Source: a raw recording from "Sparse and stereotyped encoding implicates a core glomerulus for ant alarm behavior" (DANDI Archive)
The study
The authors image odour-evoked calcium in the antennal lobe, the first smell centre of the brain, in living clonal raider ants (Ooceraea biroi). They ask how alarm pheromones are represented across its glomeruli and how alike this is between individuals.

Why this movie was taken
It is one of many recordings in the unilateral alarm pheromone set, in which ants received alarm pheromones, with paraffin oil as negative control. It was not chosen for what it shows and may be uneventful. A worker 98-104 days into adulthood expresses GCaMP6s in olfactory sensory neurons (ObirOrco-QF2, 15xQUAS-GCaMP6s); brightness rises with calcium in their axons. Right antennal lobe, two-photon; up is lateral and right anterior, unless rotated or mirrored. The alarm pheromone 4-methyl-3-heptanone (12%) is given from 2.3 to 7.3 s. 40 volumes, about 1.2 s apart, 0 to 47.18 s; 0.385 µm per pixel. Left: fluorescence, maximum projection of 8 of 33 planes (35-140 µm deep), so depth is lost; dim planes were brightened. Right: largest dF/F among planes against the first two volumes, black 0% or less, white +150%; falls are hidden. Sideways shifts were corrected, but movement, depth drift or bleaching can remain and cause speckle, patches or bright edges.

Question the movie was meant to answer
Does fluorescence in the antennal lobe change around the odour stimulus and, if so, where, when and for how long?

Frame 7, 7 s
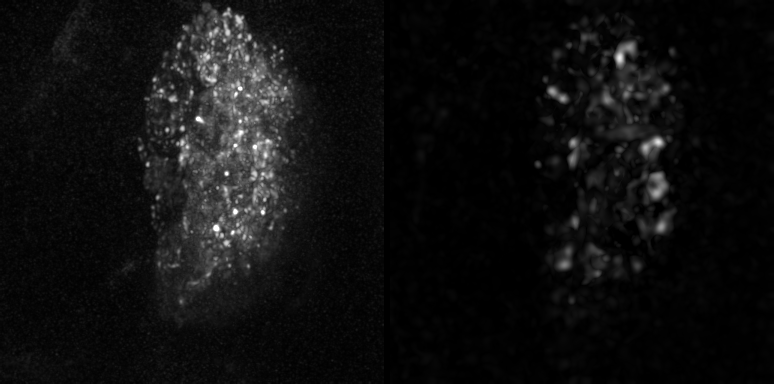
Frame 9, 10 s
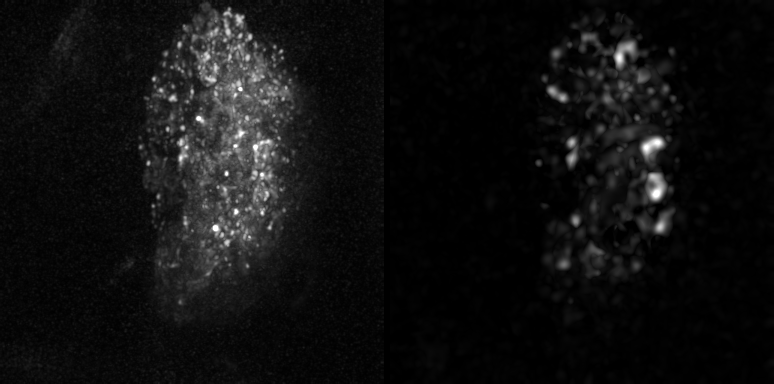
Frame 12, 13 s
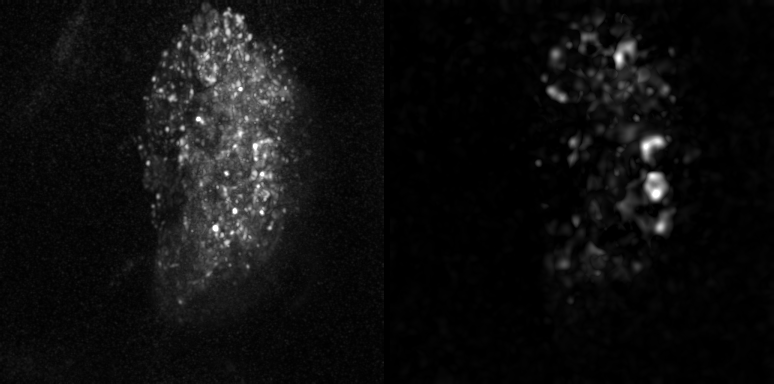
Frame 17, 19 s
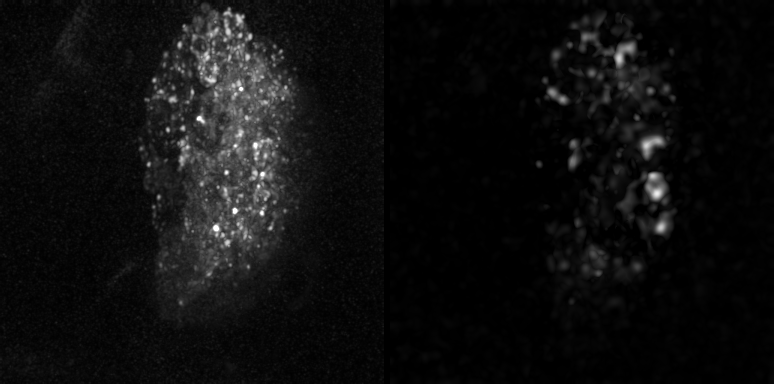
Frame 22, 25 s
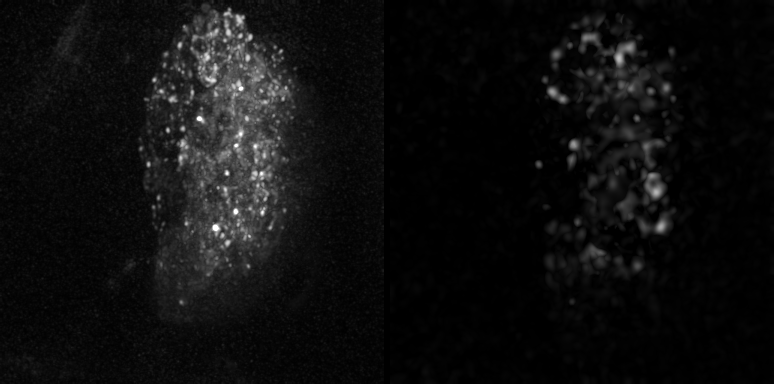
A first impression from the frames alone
A glomerulus-sized site rises late in the pulse and outlasts it by tens of seconds. Seen: the rounded patch emerges at about 6 s, strengthens after the valve closes at 7.3 s, holds to about 15 s and fades unevenly to a remnant by 47 s, staying in place. Known: GCaMP6s usually decays within a few seconds, so indicator kinetics alone should not give this tail. Inference: sensory terminals may receive prolonged input from continued receptor firing or clinging vapour, or presynaptic calcium may clear slowly. A prolonged input could keep an alarm signal active after the source is gone. Drift and bleaching contaminate the decay, and there is no oil trial here.

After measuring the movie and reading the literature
Ant smell site briefly outlasts an alarm odour
In two of two recordings from one ant, a small site in the first smell centre brightened as a puff of alarm odour ended and took about 10 to 20 more seconds to fade by half; the faint glow left at the end of this recording is no more than chance and is mostly a shift of the tissue.

Three tests the claim needs could not be run: there is no paraffin-oil movie, no single-plane data and no vapour measurement. Everything below concerns one ant: two trials with this odour and one with another.

A glomerulus-sized site does brighten late in the pulse. Displayed dF/F is 12-13% in frames 3-5, 33% at 6.0 s, 87% at 8.5 s and 99% at 13.3 s. None of 1,646 random placements rose as much.

The baseline is flawed. Between frames 2 and 3 the tissue appears to slip in depth, and frames 1-2 are the reference for the dF/F panel. I therefore re-referenced the fluorescence panel to frames 4-5 and to a surrounding ring. The site is +38% in frames 8-13, +35% in frames 14-18 and +27% in frames 19-24, above all 583 random placements each time. By frames 29-33 and 37-40 it is +7% and +6%, within chance. The response thus outlasts the valve by about 20 s, and the 47 s remnant is not supported. The patch holds several puncta of unequal duration.

The repeat trial shows the rise at the registered position (half-rise 7.3 s, half-fall 19.4 s), but less decisively: +30% in frames 8-13 (1.4% of random placements as high), +19% in frames 14-18 (3%) and +10.5% in frames 19-24 (6.6%). That trial has a similar early slip. With 6-methyl-5-hepten-2-one the site shows no rise while a neighbouring region responds strongly; its surround-corrected signal falls slightly. In three movies of other ants some site outlasts the pulse, but I could not match it to this one.

Projection matters: a maximum over eight planes, and over their dF/F, favours increases and cannot exclude signal passing between depths. Stable puncta and steady correlation after frame 3 argue against it. Without surround correction, fluorescence ends below the frame 4-5 level, so drift or bleaching affects the measured decay.

I infer an ordinary odour-selective response of sensory terminals, slow to decay. Its lateness fits a sister paper's protocol, which treats frames 1-5 as before responses, frames 9-14 as the peak and integrates to frame 40. Why it decays slowly is untested: vapour, continued firing and slow terminal calcium all remain.

The nearest paper opened is that sister paper, PMC11265976. Prolonged sensory-axon calcium is also described in Drosophila, and slow returns in Camponotus projection neurons. The source paper could not be opened. What is left as new is a decay time for one site in one ant. A prolonged alarm message to the brain is not shown.

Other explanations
1. Depth slip or drift alone (about 10%). It explains the frame 3-5 step and most or all of the 47 s remnant. It does not readily explain a rise at frames 6-8 that reverses to the post-slip level and recurs in the second trial.
2. Air or paraffin (mechanical) response (about 7%). Needs an oil trial, not available. Against: the other-odour trial (n = 1) shows no rise at this site.
3. Signal handed between planes in the maximum projection (about 5%). Cannot be excluded without single planes; the puncta stay in place and no later abrupt step occurs.
4. Lingering vapour as cause of the tail (about 40%, inside the best explanation). Needs a vapour detector. Sites in one trial decay differently (hook 18, rounded 25, medial 33 s), but receptors of unequal sensitivity would do the same.
5. Indicator kinetics alone (about 5% as whole cause of the tail). GCaMP6s decays in seconds (established knowledge); sites with the same indicator differ.

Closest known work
Nearest: PMC11265976 (opened): same line, indicator and alarm odour; baseline frames 1-5, peak frames 9-14, responses integrated to frame 40, and one slower decline (PGb to 3-hexanone in old ants). Differs: ages, 3% or 48% odour, no decay time for this site.
PMC5960692 (passages): prolonged, odour-specific post-stimulus calcium in Drosophila sensory axons, with steep odour offset measured by photoionisation detector; different species and indicator.
PMC2841603 (passages): Camponotus projection neurons return slowly over several seconds, sometimes with a prolonged tonic part; different neurons, 1 s odour.
PMC6581506 (passages): Drosophila sensory-terminal calcium sustained during long stimulation; not a post-offset tail.
PMC4994068 (abstract only): presynaptic GABA receptors shape terminal responses under sustained input.
What is left as new: only the decay time of one site in one ant.

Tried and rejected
Rejected: a real residual response at 47 s (inside chance in 2 of 2 trials); pure motion as the whole cause; lateness as a special off-response (rise starts before valve closure). Not usable: exponential time constants (28 +/- 7 s and 19 +/- 2 s; main fit hit its offset bound); matching the site between ants. Not possible: oil control, single-plane traces, reference fluorophore, vapour.

